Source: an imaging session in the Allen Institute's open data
# Pictures and their echoes in the upper layers of mouse visual cortex

One neuron in this recording picked out a single photograph from eight, yet answered it only after it had gone. It fired in the grey gap after 68 of that picture's 595 showings, eight times as often as after the others, and never in that picture's usual window for a visual response. It also needed the eye to be pointing the right way. With the gaze to one side it answered about one showing in five, and with the gaze to the other side it answered none.

It was the clearest member of a larger group. In this patch of primary visual cortex, a third of the excitatory cells that followed the rhythm of a flashing picture did so in the gaps between flashes. Most of these were selective for the picture just seen. Two were at least as busy when the screen stayed blank, and one of those produced more spontaneous activity than all the other recorded cells together. The circuit divides its work by time as well as by picture, and it keeps working through the blank intervals that experiments often treat as baseline.

## The circuit and the experiment

Excitatory neurons in layer 2/3 of primary visual cortex combine input from layer 4, from their neighbours and from other areas, and pass the result to higher visual cortex. Strong local inhibition keeps most of them quiet. Among the inhibitory cells, those containing somatostatin restrain excitatory dendrites. Those containing vasoactive intestinal peptide (VIP) inhibit the somatostatin cells and so can loosen that restraint.

Here 51 excitatory neurons were imaged 175 micrometres deep, in a single field about 350 by 400 micrometres, in a 114-day-old female mouse. She had been trained to report changes between eight natural pictures and had seen them in 19 earlier sessions. On this day she only watched and received no reward. She ran for just 4% of the picture hour, so this is mostly the cortex of a resting animal viewing very familiar things.

A picture appeared for 250 milliseconds, followed by 500 milliseconds of grey, and repeated about a dozen times before another replaced it. The hour held 4,586 flashes, 351 changes and 220 omitted flashes. Five minutes of steady grey came before and after, and a 30-second film then played ten times. A trace of screen light reaching the microscope confirmed the picture timing to within one imaging frame, 32 milliseconds.

The cells carried the calcium indicator GCaMP6f. An "event" below is a detected rise in calcium, and a long burst can count as several. Calibration in similar mice shows that most isolated spikes go undetected (eLife, 2021), so a silent cell here is one that is not bursting. Fluorescence is plotted in multiples of each cell's measurement noise, with the surrounding tissue's glow removed. Ranges in brackets are 95% confidence intervals.

## Few cells answer any one picture

The median cell produced 0.65 events per minute during the pictures. In 55% of flash-and-gap cycles, none of the 51 cells produced one, and five cells supplied 42% of all events. This scant activity was well organised. Thirty-two cells fired at a consistent point in the cycle, and 26 distinguished between pictures, in both cases beyond what shuffled data gave.

A single flash could be identified from the population 47% of the time on held-out trials, where guessing gives 12.5%. The three strongest cells alone reached 36%, mostly by recognising two pictures. The best of them responded on 87% of showings of its picture, with a fluorescence rise it reached on only 1% of other flashes.

Neighbours were no more alike than distant cells. Beyond 20 micrometres, within which signals could blur together, distance predicted neither picture preference nor shared trial-to-trial fluctuation (both rank correlations near zero). The average pair's fluctuations correlated at less than 0.01, a figure that measurement noise pulls down. This fits the known intermingling of preferences in mouse cortex. The probable mechanism is selective input meeting a high, inhibition-set threshold, so that only the best-matched cells burst.

## A second wave follows the picture's disappearance

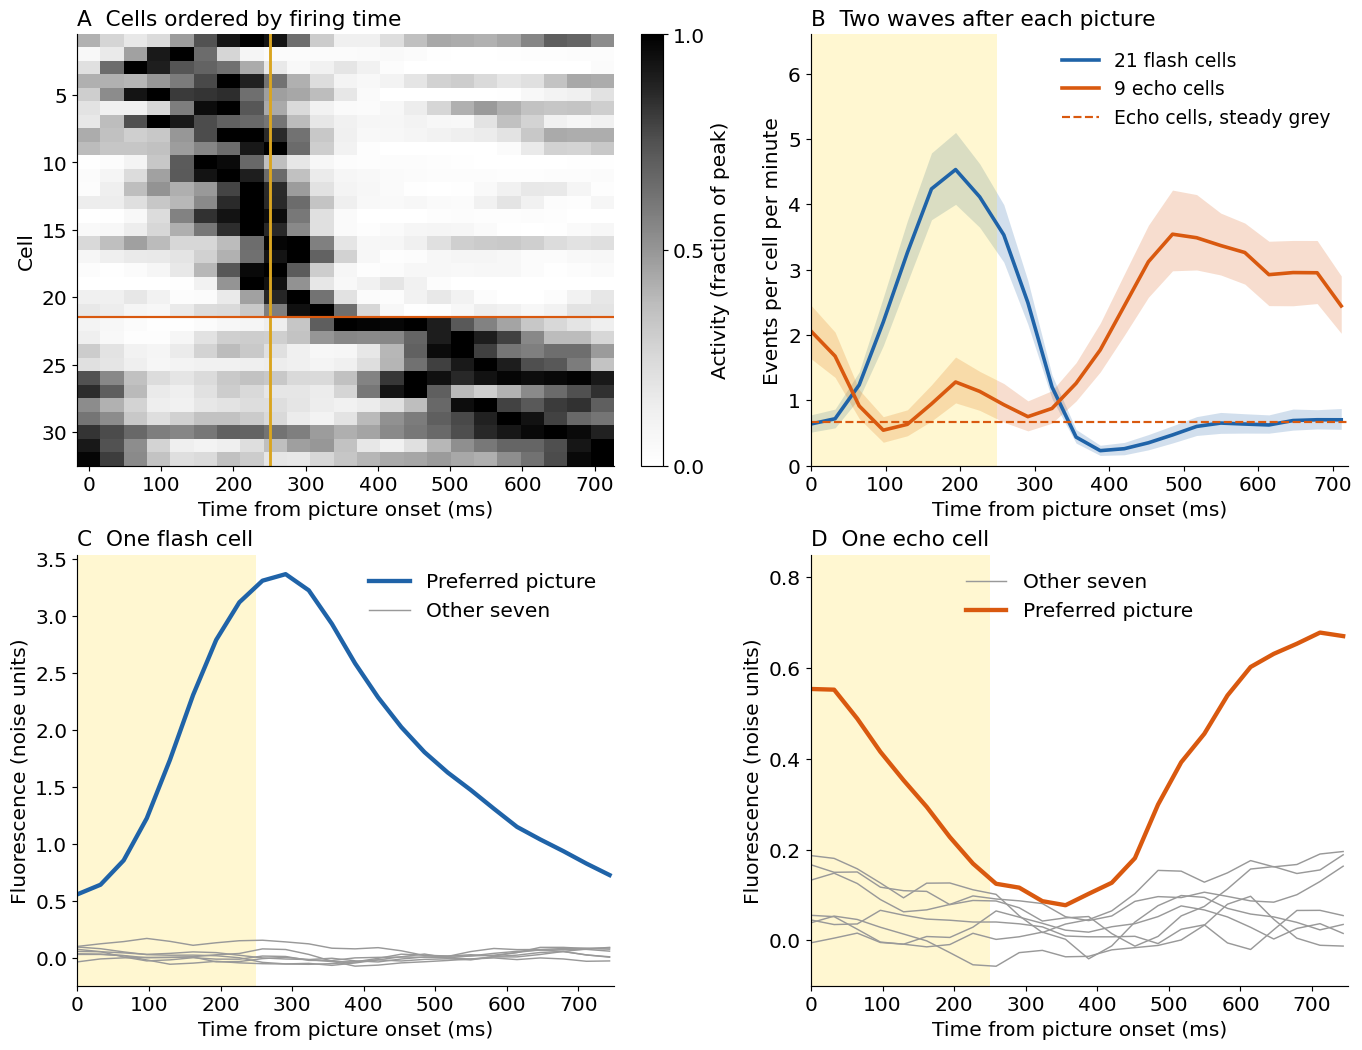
*Yellow marks the picture, or its end in A. In A, cells below the orange line fire in the gap. In D, the high starting level is left over from the previous gap.*

The 32 timed cells formed two groups. Twenty-one "flash cells" had mean firing times between about 120 and 290 milliseconds after picture onset. Eleven fired between about 440 and 680 milliseconds, when the screen was grey again. No timed cell's mean fell between these ranges, and 31 of the 32 kept their group in two independent halves of the trials. The two groups were spatially intermingled.

A cell could fire in the gap simply because pictures interrupt its spontaneous activity. That description partly suits two of the eleven, which return below. The other nine, called "echo cells" here, fired far more after a picture than without one. They produced 3.0 events per minute in the gap, 0.9 during the flash response and 0.7 on steady grey, though at least two also answered the onset of a different picture. The gap rate was the same when the mouse stood still. Its timing held whether the surrounding glow was removed lightly or completely, and neither brain movement nor running followed the flash rhythm appreciably.

The echo also carried the picture's identity. Seven of the nine cells were individually selective. On held-out trials, the group fired 4.0 times as often (3.1–5.2) after each cell's preferred picture as after the others. Flash cells were sharper, at about 11 times. After a change, the very first echo already favoured the new picture in fluorescence, by 2.9 times (1.3–6.7), with no preference left for the old one. The sparser event counts pointed the same way but were inconclusive.

The simplest mechanism is a response to the picture's removal. Echo activity peaked about 240 milliseconds after offset, not much longer than the 190 milliseconds flash cells took after onset. To an adapted retina, the return to grey resembles a faint negative of the picture, which would drive a different set of cortical cells. Rebound from picture-specific inhibition could do the same.

Late, orientation-selective responses have been described in mouse layer 2/3 after very brief flashes (Funayama and colleagues, PLoS Biology, 2015). That study found no clear late field potential for flashes longer than 200 milliseconds, so its phenomenon may differ from this one. Nor can this session exclude anticipation, since the next picture was nearly always the same as the last. A sensory after-response is the more economical guess.

## The eye's position changes which cells respond

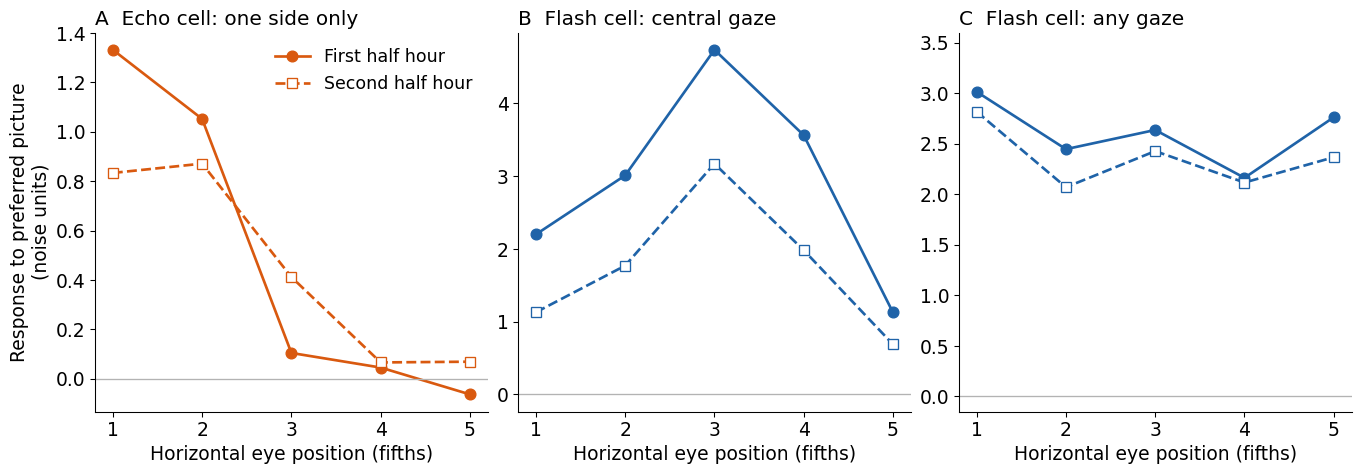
*Responses of three cells while the mouse stood still. A is the echo cell shown above. Each pattern repeats in both halves of the hour.*

The head was fixed, but the eye jumped sideways and drifted back throughout the hour. In 11 of the 32 timed cells, the response to the preferred picture depended on horizontal eye position. This held in the stationary mouse after allowing for pupil size, brain movement and time in the session.

The clearest echo cell fired after 58 of 263 showings with the eye in one outer third of its positions, and after none of 147 in the opposite third. One strong flash cell responded four to five times more at central gaze than at one extreme. Gaze accounted for 27% of its remaining trial-to-trial variation, against 2–8% in most other gaze-dependent cells. The most dependable flash cell, in contrast, responded well at every position.

Summed over flash cells, these effects cancelled: the group produced 3.1, 3.3 and 3.0 events per minute across the three thirds of eye position. Gaze changed which cells spoke while leaving the total about the same.

The probable cause is that an eye movement slides a different part of the picture over each receptive field, the small region of the retina to which a cell listens. Receptive fields were not mapped, so a direct eye-position signal remains possible. If the retinal explanation is right, the echo is a trace of a local feature at a particular place on the retina. Some of the apparent unreliability of these cells is then accurate reporting of an input that has moved.

## The two strongest flash cells adapt in one step and recover in one pause

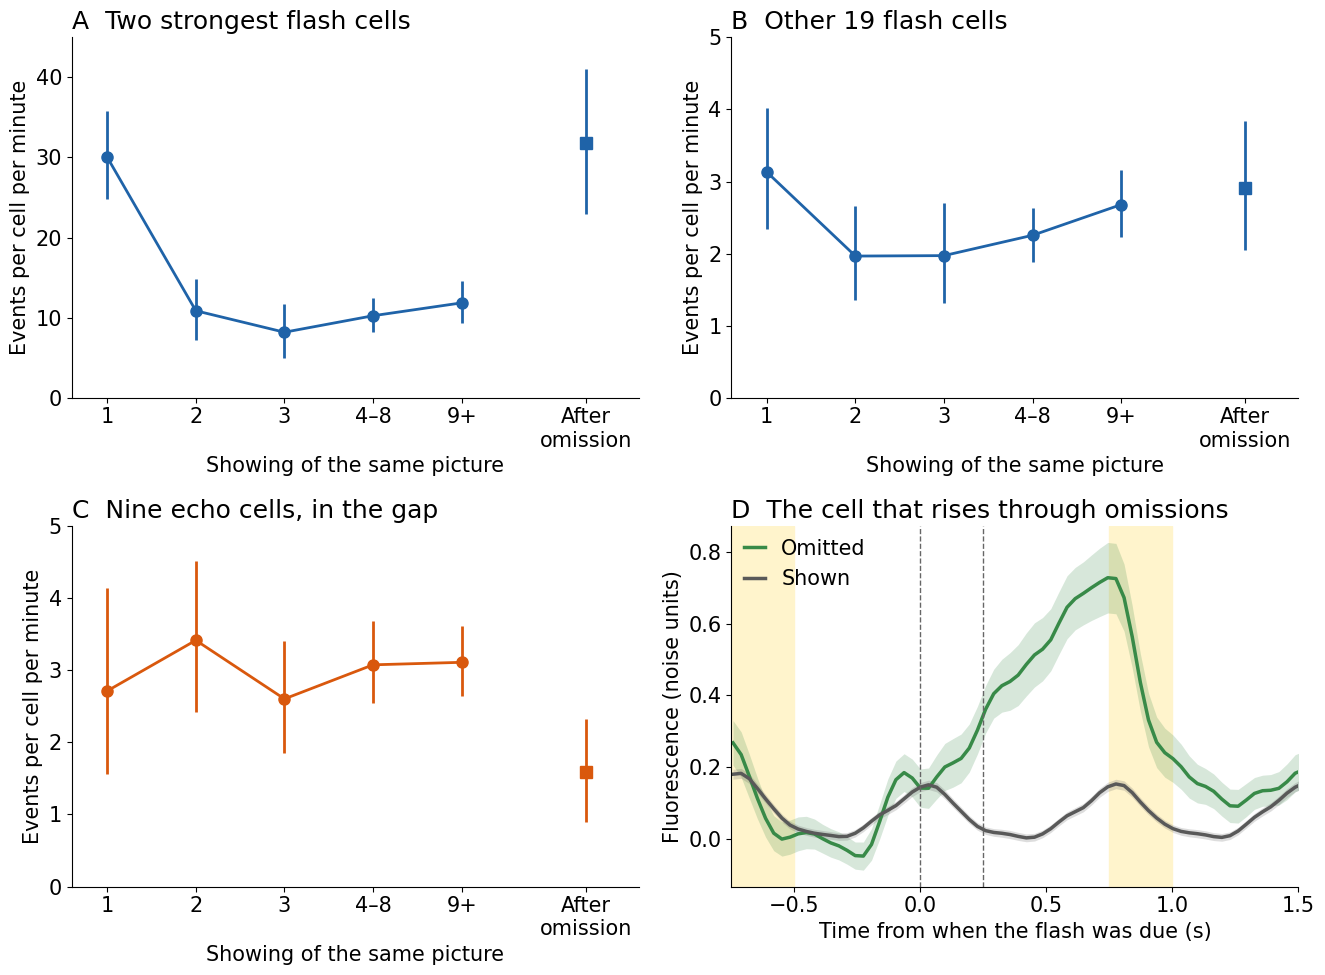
*A to C show event rates with 95% intervals; A has a larger scale. In D, yellow marks pictures, dashed lines mark the shown or omitted flash, and bands are standard errors.*

Together, flash cells responded 1.7 times as strongly (1.5–2.1) to a picture's first showing as to its fourth and later ones, with no difference in pupil size. Three-quarters of that advantage came from the two strongest cells. They produced 30 events per minute on the first showing and 11 on the second, with no lasting decline after that. In the other 19 cells the advantage was small and uncertain, 1.3 times (0.95–1.65).

The picture did not have to change for the response to recover. One omitted flash lengthened the grey interval from 0.5 to 1.25 seconds, and the same picture then drew 1.7 times (1.4–2.1) the group's adapted response. Again the two cells carried the effect, returning to 32 events per minute, while the rest showed no clear gain (1.2 times, 0.8–1.6). In fluorescence the pair's gains were smaller, 1.6 times after a change and 1.5 after an omission.

In these two cells, then, the enhanced response to a change needs no special change detector. Inputs that tire with use and recover in about a second would explain it, and short-term synaptic depression is a likely candidate.

Echo cells showed no first-showing advantage. Their first echo was 0.86 times (0.50–1.29) the size of later ones. Their event rate roughly halved in the cycle after an omission, though fluorescence did not confirm this. A process that builds during stimulation and is released afterwards could behave this way, but that is a guess.

## An omission lets late activity run on

When a flash failed to appear, flash cells stayed near their resting rate. Echo cells continued. They produced 2.6 events per minute in the empty slot (20 events in all), against 0.9 when a picture filled it. Their activity can therefore last at least 0.6 to 0.8 seconds after a picture ends, and normally the next picture cuts it short.

Only one of the 51 cells clearly increased its fluorescence through omissions. It was one of the two gap-firing cells that stayed active on steady grey, and its signal had to be separated from an overlapping neighbour's. It produced 21 events per minute during an omission, against 5 in an ordinary gap and 7 on steady grey. Its rise began as in any gap, but most of it came after the missing flash was due, and it collapsed when a picture returned. Because it overshot its steady-grey rate, release from suppression alone is not enough, and some rebound or added drive is needed.

Other work points the same way. With familiar pictures, VIP cells ramp up between flashes and through omissions, while only about 2% of excitatory cells respond to omissions (Garrett and colleagues, eLife, 2020). Electrical recordings in this task found visual cortical firing ramping through the omitted flash without interruption (Science Advances, 2025). A VIP ramp might lift inhibition from this cell, but no inhibitory cells were recorded. Nothing here requires, or excludes, a signal that a prediction has failed.

## The busiest cell prefers an empty screen

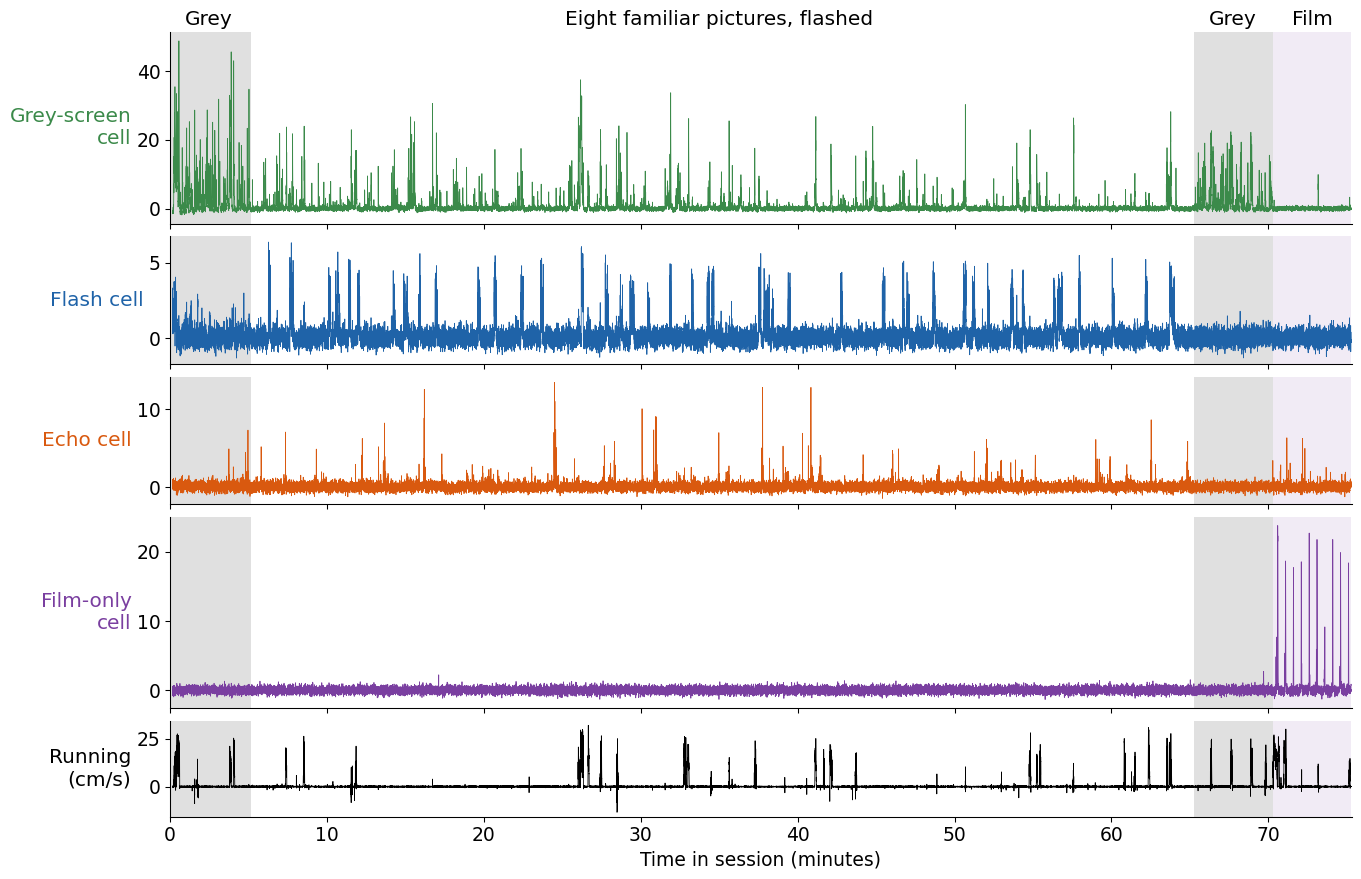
*Four cells across the whole session, in noise units, above the mouse's running speed.*

The other grey-screen cell dominated the field's spontaneous activity. On steady grey it produced 61% of all events from the 51 cells. Its rate was 56 events per minute on grey, 13 during the flashing pictures and 1.4 during the film.

A fading signal cannot explain this. With the mouse still, the cell went from 3.5 events per minute in the last two minutes of pictures to 36 in the first two minutes of grey. Not every picture suppressed it, however. In the still mouse, six pictures almost silenced it while they were on, to below one event per minute. The other two excited it, to 32 events per minute against 15 in their gaps, so its late average timing hides a flash response.

Running raised its rate on grey from 35 to 220 events per minute. Vision could override this drive, since running during the film brought only 11, though each of these running figures rests on less than a minute. Flash-cell responses were also 2.8 times (2.0–3.7) larger during running, in line with the well-known effect of locomotion. Running shifted the eye too, and at similar gaze the gain was about twofold. Echo cells showed no consistent gain, and only two of the nine increased.

Suppression by contrast combined with excitation by running is a known signature of VIP cells, and layer 2/3 holds more excitatory cells preferring low contrast than deeper layers do (Millman and colleagues, eLife, 2020). This cell carries an excitatory genetic label yet partly shares that profile. It may sit in a pathway that VIP cells release from inhibition. A stray labelled interneuron cannot be ruled out.

## The film reshuffles which cells are active

With the mouse still, the film drew twice as much activity as the familiar pictures, 2.4 against 1.2 events per cell per minute, even at matched pupil size. Twenty-one cells responded at repeatable moments, most of them also timed to the pictures. Yet a cell's activity during the pictures said little about its activity during the film (rank correlation 0.17, not significant).

The three strongest flash cells gave only one to four events each in the whole film. The best film cell had produced six small events in the hour of pictures. It then produced 81 in five minutes, bursting about 19 seconds into each of the ten repeats. Seven of the 19 cells with no timed response to the pictures followed the film, so their silence had reflected a lack of the right stimulus.

Seven of the nine echo cells followed the film, against six of the 21 flash cells (p = 0.02, in a comparison suggested by the data). Echo cells may be tuned to changes over time, which moving scenes supply often. But they were already the more active group by then, and relative to that activity their advantage was not significant. The film also differed in content and familiarity and came last, so why it drew more activity is open.

## What lasts over the hour, and what remains open

The population did not tire overall. With the mouse still, it produced 1.18 events per cell per minute in the first 20 minutes of pictures and 1.21 in the last 20. Individual cells moved more, and at least a quarter of the timed cells doubled or halved their rate. Echoes grew 1.4 times (1.0–1.9), while the busiest cell fell from 12 to 4.5 events per minute. Resting brightness also shifted, down by a third in one cell and up by nearly half in another, which suggests that the focal plane crept. Brightness changes did not reliably predict rate changes, but the slow shifts cannot safely be called plasticity.

These proportions come from one small, unevenly bright field in one mouse, and cells that never became active were probably missed. The three groups are descriptions of behaviour and may not be distinct cell types. Whether training created the echoes is unknown. What the session does show is that one excitatory population carries a fast report of what has appeared, a later signal that identifies what has just gone, and, in a couple of cells, activity that is strongest when there is nothing to see.

